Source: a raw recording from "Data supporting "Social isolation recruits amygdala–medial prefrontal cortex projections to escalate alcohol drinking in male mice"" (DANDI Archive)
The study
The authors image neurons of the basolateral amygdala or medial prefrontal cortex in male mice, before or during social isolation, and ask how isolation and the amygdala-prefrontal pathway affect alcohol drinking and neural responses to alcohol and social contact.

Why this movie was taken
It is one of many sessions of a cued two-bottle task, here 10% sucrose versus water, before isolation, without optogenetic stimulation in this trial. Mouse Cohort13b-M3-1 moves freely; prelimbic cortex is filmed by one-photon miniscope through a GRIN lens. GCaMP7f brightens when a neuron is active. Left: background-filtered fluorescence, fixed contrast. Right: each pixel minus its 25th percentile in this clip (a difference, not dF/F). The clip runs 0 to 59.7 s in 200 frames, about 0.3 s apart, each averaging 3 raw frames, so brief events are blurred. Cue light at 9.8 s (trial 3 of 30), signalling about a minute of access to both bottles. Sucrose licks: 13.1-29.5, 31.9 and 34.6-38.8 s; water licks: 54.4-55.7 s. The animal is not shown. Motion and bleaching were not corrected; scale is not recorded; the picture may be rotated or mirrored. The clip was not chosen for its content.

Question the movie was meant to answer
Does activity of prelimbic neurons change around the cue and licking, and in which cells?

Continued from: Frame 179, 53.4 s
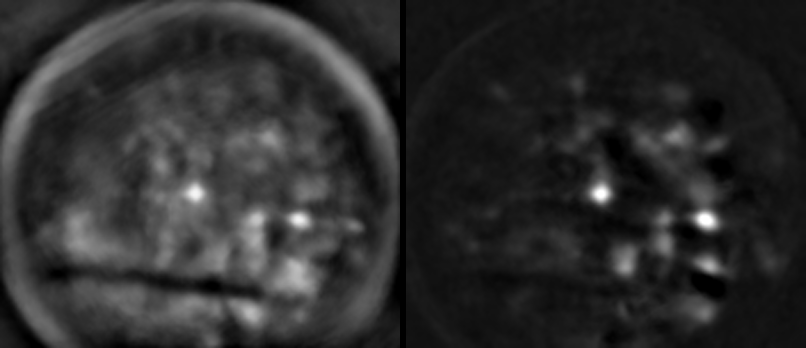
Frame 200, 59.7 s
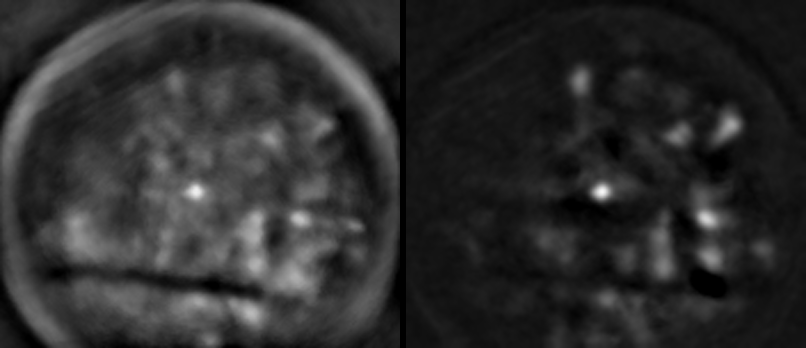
Two prelimbic neurons stay strongly active through the brief water bout (54.4 to 55.7 s) and then wind down, while others switch on in sequence. The compact cell near the lens centre stays bright until about 56.4 s, then dims gradually; the compact source toward the margin peaks near 54.6 s and declines from there. Because both rose before the first lick, approach or expectation fits their onset better than taste, and slowly clearing calcium may prolong their signal.

The clearest match to the licks is a cell closer to the rim that is silent until 54.3 s, rises from 54.6 s, peaks near 56.5 s and fades; a neighbour joins from about 55.5 s. Another cell right beside them starts only after 57.3 s and climbs to the end, so these are separate neurons. Diffuse signal beside the marginal source grows from before the first lick to about 55.2 s and then fades. From about 55.8 s, just after the last lick, the vessel cluster's early inner neighbour fires again, peaking near 57.9 s, and a cell far from the vessel rises after 58 s. These late onsets could reflect disengagement, outcome evaluation or unseen movement; motion increases after 58 s and may contribute locally. Across this trial, no one ensemble dominates, and only repeated trials could tie any neuron to the cue, sucrose or water.

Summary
Prelimbic neurons carry changing combinations of input related to reward, action and internal state, and GCaMP7f reports their firing as calcium that rises with spikes and clears more slowly. Bright cells here mostly fade with a time constant near 6 s, so an onset dates firing better than a fade. A sparse set of cells was already active at 0 s and turning over before the cue at 9.8 s. No joint response followed the light, but three sources rose from 9.9 s. A second wave began at about 12.6 s, before the first sucrose lick at 13.1 s, and recruitment grew to 16-19 s. It slackened late in the bout, then three cells rose together from 28.2 to 28.5 s, before licking stopped. The largest recruitment came as licking resumed at 34.6 s, and several of those cells began to fall at 38.4-39.3 s, as it ended. One central and one marginal cell rose together from 46.5 s and again about 2 s before water licking at 54.4 s; another cell rose with the water licks at 54.6 s.

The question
The movie answers this partly. Activity changes around licking both in single cells and, at times, across much of the active tissue. The share of it brightening averages 7% but reaches 16% at 35.1 s; the first 3 s of the renewed bout reach twice the average, matched by at most 1% of random time shifts, against 1.5 times (not unusual) for the first bout and no increase for the 3 s after the cue. Best candidates are the source between centre and margin and those by the vessel (9.9 s) for the cue; the round cell away from the vessel (12.6 s and 28.2 s) for the start and end of drinking; the central cell and compact partner (34.5-39.3 s) for ongoing licking; the elongated marginal source and a vessel-cluster source (39.3-40.2 s) for bout end; and a cell near the rim (54.6 s) for water. But rises also occur at 0-9.6 s and 42-48 s without licks. One trial, with the animal unseen, cannot assign cells to events.

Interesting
First, the surge at 34.6 s and the shared turning point near 38.8 s look like an input lasting as long as the bout. In rats, licking activates many prelimbic neurons (PMC3622888). I am fairly confident of the timing, not the cause; one other mouse shows a similar surge when it begins its main bout, others a weak one or none. Average all 30 trials on bout onset and offset.

Second, one neuron near the lens centre rises a second before sucrose licking resumes (33.5 s), again with no lick near (46.8 s), and before water (52.2 s). It may signal approach to either bottle, or movement. Confidence is low; video of the animal would test it.

Third, adjacent cells often take different courses, as within the broad patch (18-24 s) and near the rim (54.6-59.7 s). Local inhibition or separate inputs could produce this. I am moderately sure, because overlapping light and background filtering can mimic it; source extraction, then two-photon imaging with interneurons labelled, would test it. The dark spot in the vessel cluster at the end is not evidence of suppression: its outer cell was active for most of the clip, so its reference level is set high, and it ends about where it began.

